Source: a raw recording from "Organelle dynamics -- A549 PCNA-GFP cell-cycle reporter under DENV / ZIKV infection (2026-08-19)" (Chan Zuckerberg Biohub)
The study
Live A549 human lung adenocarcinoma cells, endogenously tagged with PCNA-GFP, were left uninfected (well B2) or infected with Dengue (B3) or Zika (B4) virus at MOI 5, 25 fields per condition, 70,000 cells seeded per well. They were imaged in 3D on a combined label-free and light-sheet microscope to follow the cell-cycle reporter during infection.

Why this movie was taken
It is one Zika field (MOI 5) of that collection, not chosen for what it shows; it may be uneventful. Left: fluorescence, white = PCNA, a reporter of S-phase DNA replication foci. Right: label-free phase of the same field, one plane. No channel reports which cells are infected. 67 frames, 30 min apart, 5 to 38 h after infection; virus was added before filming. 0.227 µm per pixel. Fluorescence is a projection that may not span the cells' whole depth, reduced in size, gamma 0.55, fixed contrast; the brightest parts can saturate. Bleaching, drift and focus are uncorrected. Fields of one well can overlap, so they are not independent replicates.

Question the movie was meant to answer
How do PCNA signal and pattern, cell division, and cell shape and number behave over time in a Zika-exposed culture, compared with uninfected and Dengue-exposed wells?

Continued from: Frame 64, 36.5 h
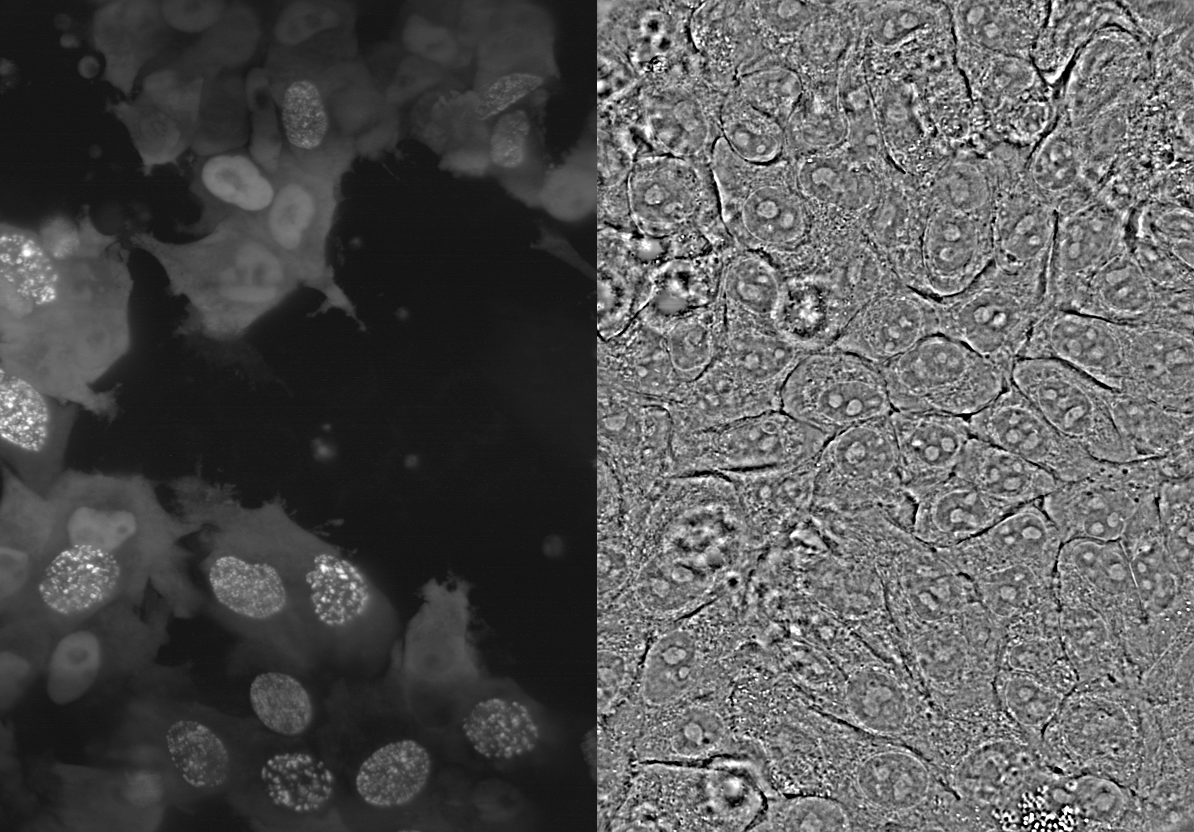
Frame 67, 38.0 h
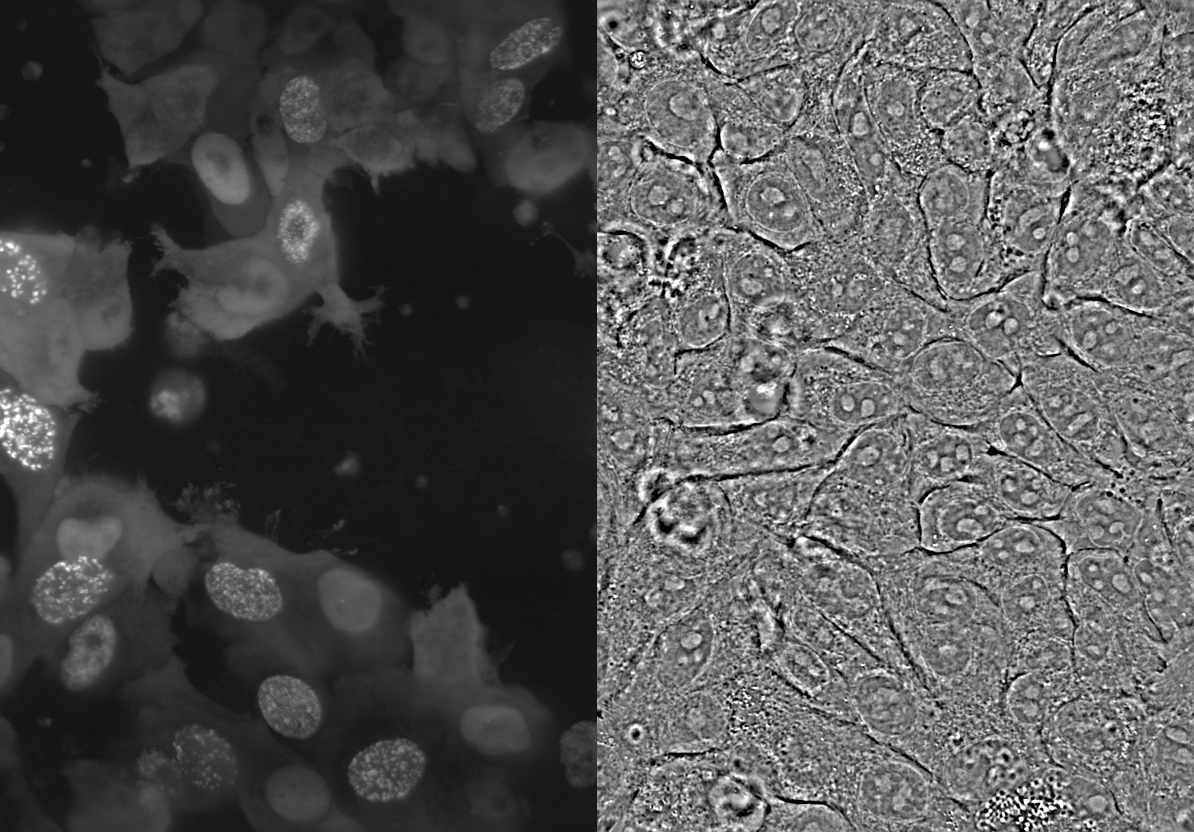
Both ends of S phase are still running as the recording closes. The right member of the lower-central pair has fewer foci by 37.0 h and is smooth by 37.5 h, about 12 h after it gained foci. One bottom nucleus loses nearly all its foci by 37.0 h, after about 13 h. The lower-right nucleus follows by 38.0 h, about 16 h after its foci appeared at 22.0 h, while the neighbour that started half an hour earlier still holds coarse foci. Clamp unloading is again abrupt, but S phase is long and differs between neighbours. None of these cells has yet divided.

Foci fill a smooth upper-central nucleus by 37.0 h and a lower-left one by 37.5 h, probably S-phase entry. In the lower-right cells born at 28.0 h, PCNA is still not concentrated in nuclei 10 h later, so slow re-import persists.

Centre-left, a rounded, refractile body with PCNA clumped to one side appears by 37.5 h, probably a detached or dying cell. The sheet remains largely continuous at 38 h, so there has been no general arrest or collapse in this Zika-exposed field; whether it differs subtly from unexposed cells needs the comparison wells.

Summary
PCNA clamps gather at replication forks in S phase and disperse when replication ends, so their pattern reports cell-cycle position. At 5 h the labelled A549 cells were asynchronous, with roughly half replicating. Nuclei often switched from smooth to focal PCNA within 30 min. Foci then coarsened over hours and collapsed, often within one step (10.5 h, 14–15 h, 28–29 h). In the best-followed cells, PCNA filled the cell body about 1.5–2 h later as the nuclear envelope broke down, and the cells rounded and divided.

Division dominated at 10–13 h and 16–17.5 h and continued to at least 33.5 h. New S-phase entries were numerous at 20–25 h, and some of these cells may be daughters of the earlier divisions. Late S phase was prominent by 36.5 h, while other nuclei were still gaining foci at 37–37.5 h. Scattered cells died from 15.5 h on. One nucleus that gained foci at 6.5 h shrank at 17.5 h, still replicating; another S-phase cell broke up at 35.5 h. Several cells on the left rounded or fragmented at 15.5–20 h, and a multi-compartment cell there, possibly the product of a deformed nucleus's division, broke up around 26–27.5 h. The surrounding sheet remained largely continuous to 38 h.

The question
This movie answers the question partly. Replication and division continued in a Zika-exposed culture: foci are present at 5, 11, 19.5, 27.5 and 38 h, chromosome plates appear at 19.5 and 27.5 h, and S-phase entry is still visible near 37 h. Most cells stayed flat and attached. Rounded, granular or fragmented cells appear at 19.5, 27.5 and 38 h, without general collapse. In one Dengue field from the same study, by contrast, many labelled cells were rounded or fragmented from about 29 h.

Cell number was not counted, and dim cells, overlap and movement across the field edge would bias a PCNA-based count. Infected cells are unidentified, so neither resistance to infection nor viral killing can be inferred. The two uninfected fields compared were sparser than this one, and one field per virus cannot establish a Zika-specific effect.

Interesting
1. S phase is long while G2 is short. Nuclei followed from first foci to collapse took about 10 to 16 h, and G2 about 1.5–2 h. Two nuclei in an uninfected field took about 15 and 16.5 h, so a long S phase is not evidence of Zika; slow forks, imaging light or this line's normal habit could explain it. G2 lasted about 3 h in two uninfected cells, too few to call a difference. I am confident of the durations here, not of their cause. Track many nuclei in all wells, with EdU pulses and a fixed infection stain.

2. PCNA is slow to return to the nucleus after division. In divisions at 16.5, 28.0 and 31.0 h, nuclear PCNA was only about 0.8–1.2 times its surroundings 1.5–2.5 h later, and in cells born at 28.0 h it was still not concentrated at 38 h. In two uninfected divisions it was about twofold after 1 h, though a third, brightly labelled pair reached only about 1.25-fold by 2.5 h. In other cells, Zika infection reduced the nuclear-pore proteins TPR, Nup153 and Nup98 by 24 h (PMC7354628), so impaired import is a plausible guess. Crowding, overlap and tag expression could contribute. Confidence is moderate. Measure nuclear-to-cytoplasmic ratios in 3D, with envelope and viral markers.

3. PCNA-dim cells divide, as the anaphase at 19.5 h shows. Labelled cells may be a mosaic subset, perhaps with untagged neighbours. I am confident of the division but not of why labelling is low. Test by PCNA immunostaining and genotyping sorted dim and bright cells.

